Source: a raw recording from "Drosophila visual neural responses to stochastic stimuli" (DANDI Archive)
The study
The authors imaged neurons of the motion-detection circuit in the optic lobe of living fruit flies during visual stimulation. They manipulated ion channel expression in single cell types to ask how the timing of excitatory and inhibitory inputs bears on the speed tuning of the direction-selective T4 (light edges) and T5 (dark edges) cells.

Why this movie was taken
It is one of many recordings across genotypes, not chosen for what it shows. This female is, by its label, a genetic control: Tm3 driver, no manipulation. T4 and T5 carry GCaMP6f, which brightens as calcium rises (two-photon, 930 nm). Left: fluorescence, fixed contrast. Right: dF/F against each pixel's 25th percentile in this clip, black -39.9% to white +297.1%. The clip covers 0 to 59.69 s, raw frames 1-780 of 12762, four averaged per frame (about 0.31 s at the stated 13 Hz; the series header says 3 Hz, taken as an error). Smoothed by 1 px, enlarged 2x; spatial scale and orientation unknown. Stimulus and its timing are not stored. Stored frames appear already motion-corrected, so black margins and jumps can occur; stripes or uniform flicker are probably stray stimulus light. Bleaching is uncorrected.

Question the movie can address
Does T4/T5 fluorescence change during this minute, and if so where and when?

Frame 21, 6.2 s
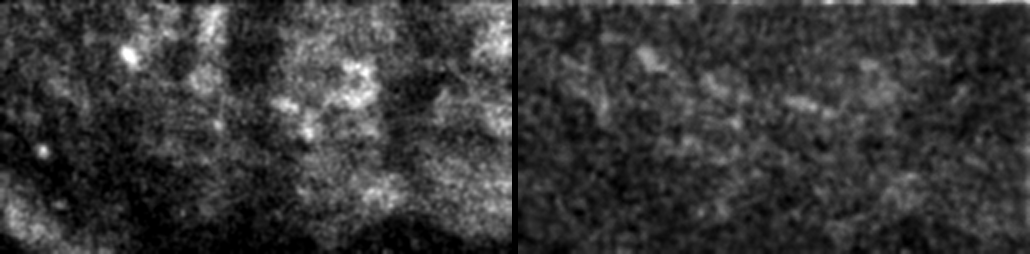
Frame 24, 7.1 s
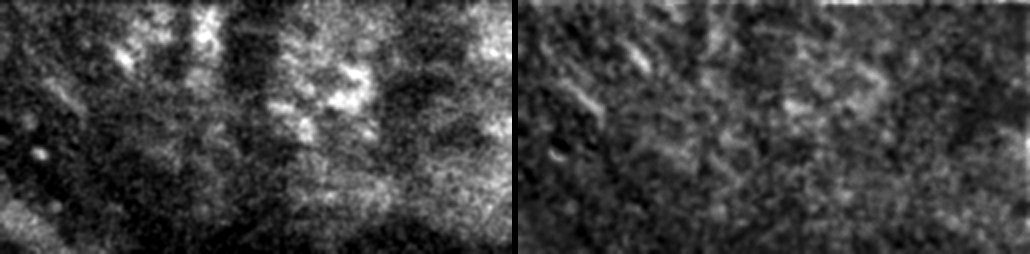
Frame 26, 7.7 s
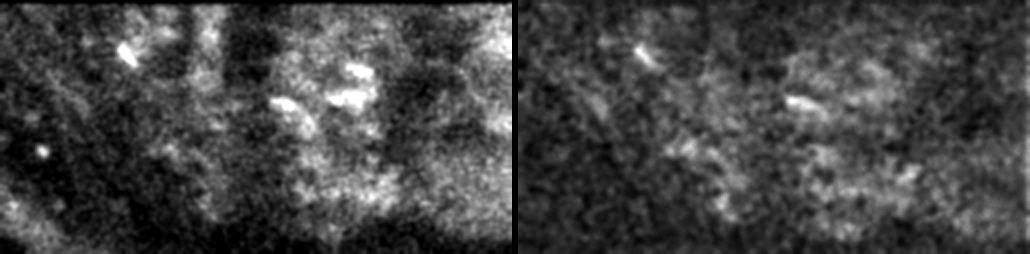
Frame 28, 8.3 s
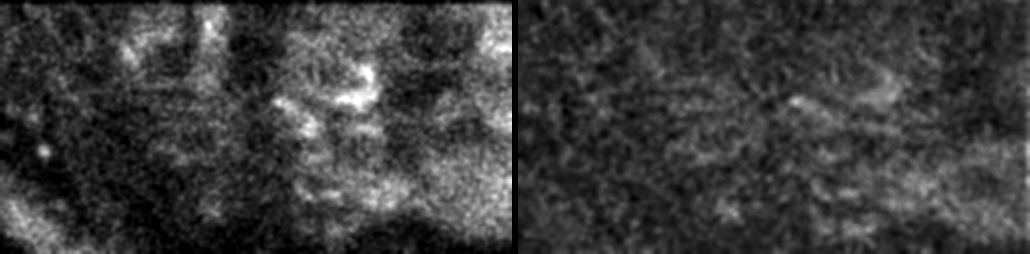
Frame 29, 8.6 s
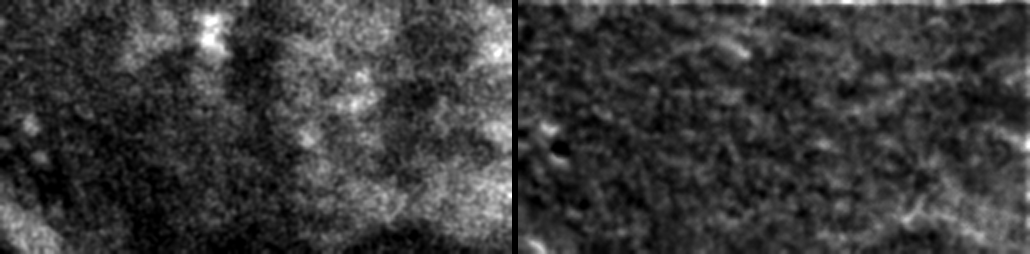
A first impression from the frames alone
The broad calcium rise does not recur one cycle later, although the local front does. The front at 10.2-11.7 s recurs at 58.2-59.7 s, 156 frames (about 48 s) later, at the same sites and pace. The broad rise at frames 20-29 should then recur at frames 176-185 if it belonged to a repeating 48 s stimulus cycle, but the sampled frames there (53.8, 54.5, 56.0 s) are quiet. Brain displacements at 1.5, 7.1, 8.6 and 12.0 s cluster around the rise. Inference: a population-wide event outside the cycle, perhaps linked to movement or arousal of the fly, or to a stimulus shown only at the start.

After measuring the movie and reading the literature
Motion cells light up once before stimulus
In one fly, motion-detecting cells across most of the imaged brain region brightened together for about 3 seconds before the first inferred screen change, and this did not happen one stimulus cycle later, although the local response to a moving edge returned on schedule; the cause is unknown.

Untestable here: fly behaviour, the stimulus log, screen-off controls and the rest of the recording. The displacement test came out against the movement link. The observation itself holds, for one event in one fly and one cycle.

T4/T5 fluorescence rises almost everywhere at frames 20-29 (about 6-9 s): mean +52%, peak +75%, up to two thirds of labelled pixels active, regions starting within about three frames of one another. At frames 176-185, 156 frames later, 0.1% of pixels are active. The local front does return at that lag with a matching map (r = 0.93-0.94), so the empty result is meaningful.

The movie holds a clock the first reader did not use. Stray light steps up at about frame 39, down at 78, up at 109, down at 146, up at 187, and five of five other movies follow nearly the same schedule. I infer light and dark edges; direction and layer identity are not established. The broad rise comes before the first step, so it may precede the cycle, and absence one cycle later cannot by itself exclude a stimulus shown once. Main's background is also higher then than in later dark phases, so the screen state may differ. The comparison across flies is stronger: none of five is broadly active at frames 20-29 (tile maxima 0.8-6.5%, against 70%).

Focus, stray light and splicing are poor explanations: no tile dims, areas far from tissue barely change although nearby gaps do, and frames are unique. Averaging four frames cannot create a 3 s rise. Displacement does not predict brightness outside the event (r = 0.04), and the rise precedes the jumps at 24 and 29.

The event is not wholly isolated. A fainter version occurs at frames 7-12, and part of the map returns with the first dark step (r = 0.65 and 0.61). One of five other flies has a clear but smaller early event that does not recur, one a weak one. This fits irregular internal activity, but also a start-of-recording transient; I put the first at about 50%.

Global activity during walking without visual input is established (PMC10168698 is nearest). What is left is one unexplained broad T4/T5 event, a possible new case of a known kind. The source paper could not be opened. Deciding tests: the remaining raw frames, the stimulus log, and filming the legs with the screen off.

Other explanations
1. A visual stimulus shown only at the start (luminance-balanced pattern, grey screen): about 25%. For: the map resembles the dark-step response (r = 0.61); main's background is higher before the first step than in later dark phases. Against: 0 of 5 other flies respond at frames 20-29. Different fields of view or per-fly stimulus order could hide it.

2. Start-of-recording transient (laser or screen on, handling): about 20%. For: other6 and other4 are active in the first 15 frames, and main has a forerunner at 7-12. Against: main peaks at frame 26, about 8 s in, and three flies show 13% of tiles or less early.

3. Displacement or focus change: about 4%. For: jumps at frames 24 and 29; clustering P = 0.034 and 0.018, windows chosen afterwards; other6 has a jump at frame 24 followed by +0.16. Against: onset at frame 20 precedes the jumps; no dimming tiles; jump size against dF outside edge times gives r = 0.18 in main, and 0.04 without frames 20-29; -0.06 to 0.13 in the five others; jumps at 68 and 134 are followed by +0.04 and -0.01.

4. Stray light, bleaching, splicing: about 1%. Far dark areas hardly rise, the rise reverses, all 195 frames are unique.

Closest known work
Nearest opened: PMC10168698 (passages): whole-brain calcium rises with spontaneous walking, including optic lobe components, and persists with eyes painted over. Same: broad and not driven by vision. Differs: walking was measured; T4/T5 were not isolated. Left as new: one unexplained broad event in T4/T5 in one fly, with no behaviour recorded.

PMC6395010 (passages): global increase during walking but not grooming, also in norpA mutants. Same differences.

PMC9651947 (passages): walking suppresses responses of small-object visual projection neurons; cites behavioural modulation of lobula plate tangential cells and upstream circuitry. Different cells.

PMC13211874 (passages): GCaMP6f in T4/T5; no spontaneous event in the passages read. Its references name Strother 2018 on behavioural state and the ON pathway, which my search did not return.

PMC3012687 (abstract only): intrinsic activity gates visual information, electrical recording.

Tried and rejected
Stray light: areas far from tissue barely rise, though areas near tissue do. Focus change: no dimming tiles at frames 20-29. Half-length cycle: the dark phase at frames 92-104 is also quiet. Displacement as trigger: r = 0.04 outside the event and edges. Repeated frames: none.

Data handling: the clip is raw frames 1-780 of 12762, so whether broad events recur later is unknown and 'does not recur' covers one cycle only. Four-frame averaging (0.31 s) and 1 px smoothing can blur order within the rise but cannot make a 3 s, +50% change. Motion correction was applied before storage, and a single plane cannot rule out small depth shifts. The right-hand panel's per-pixel baseline was not used.

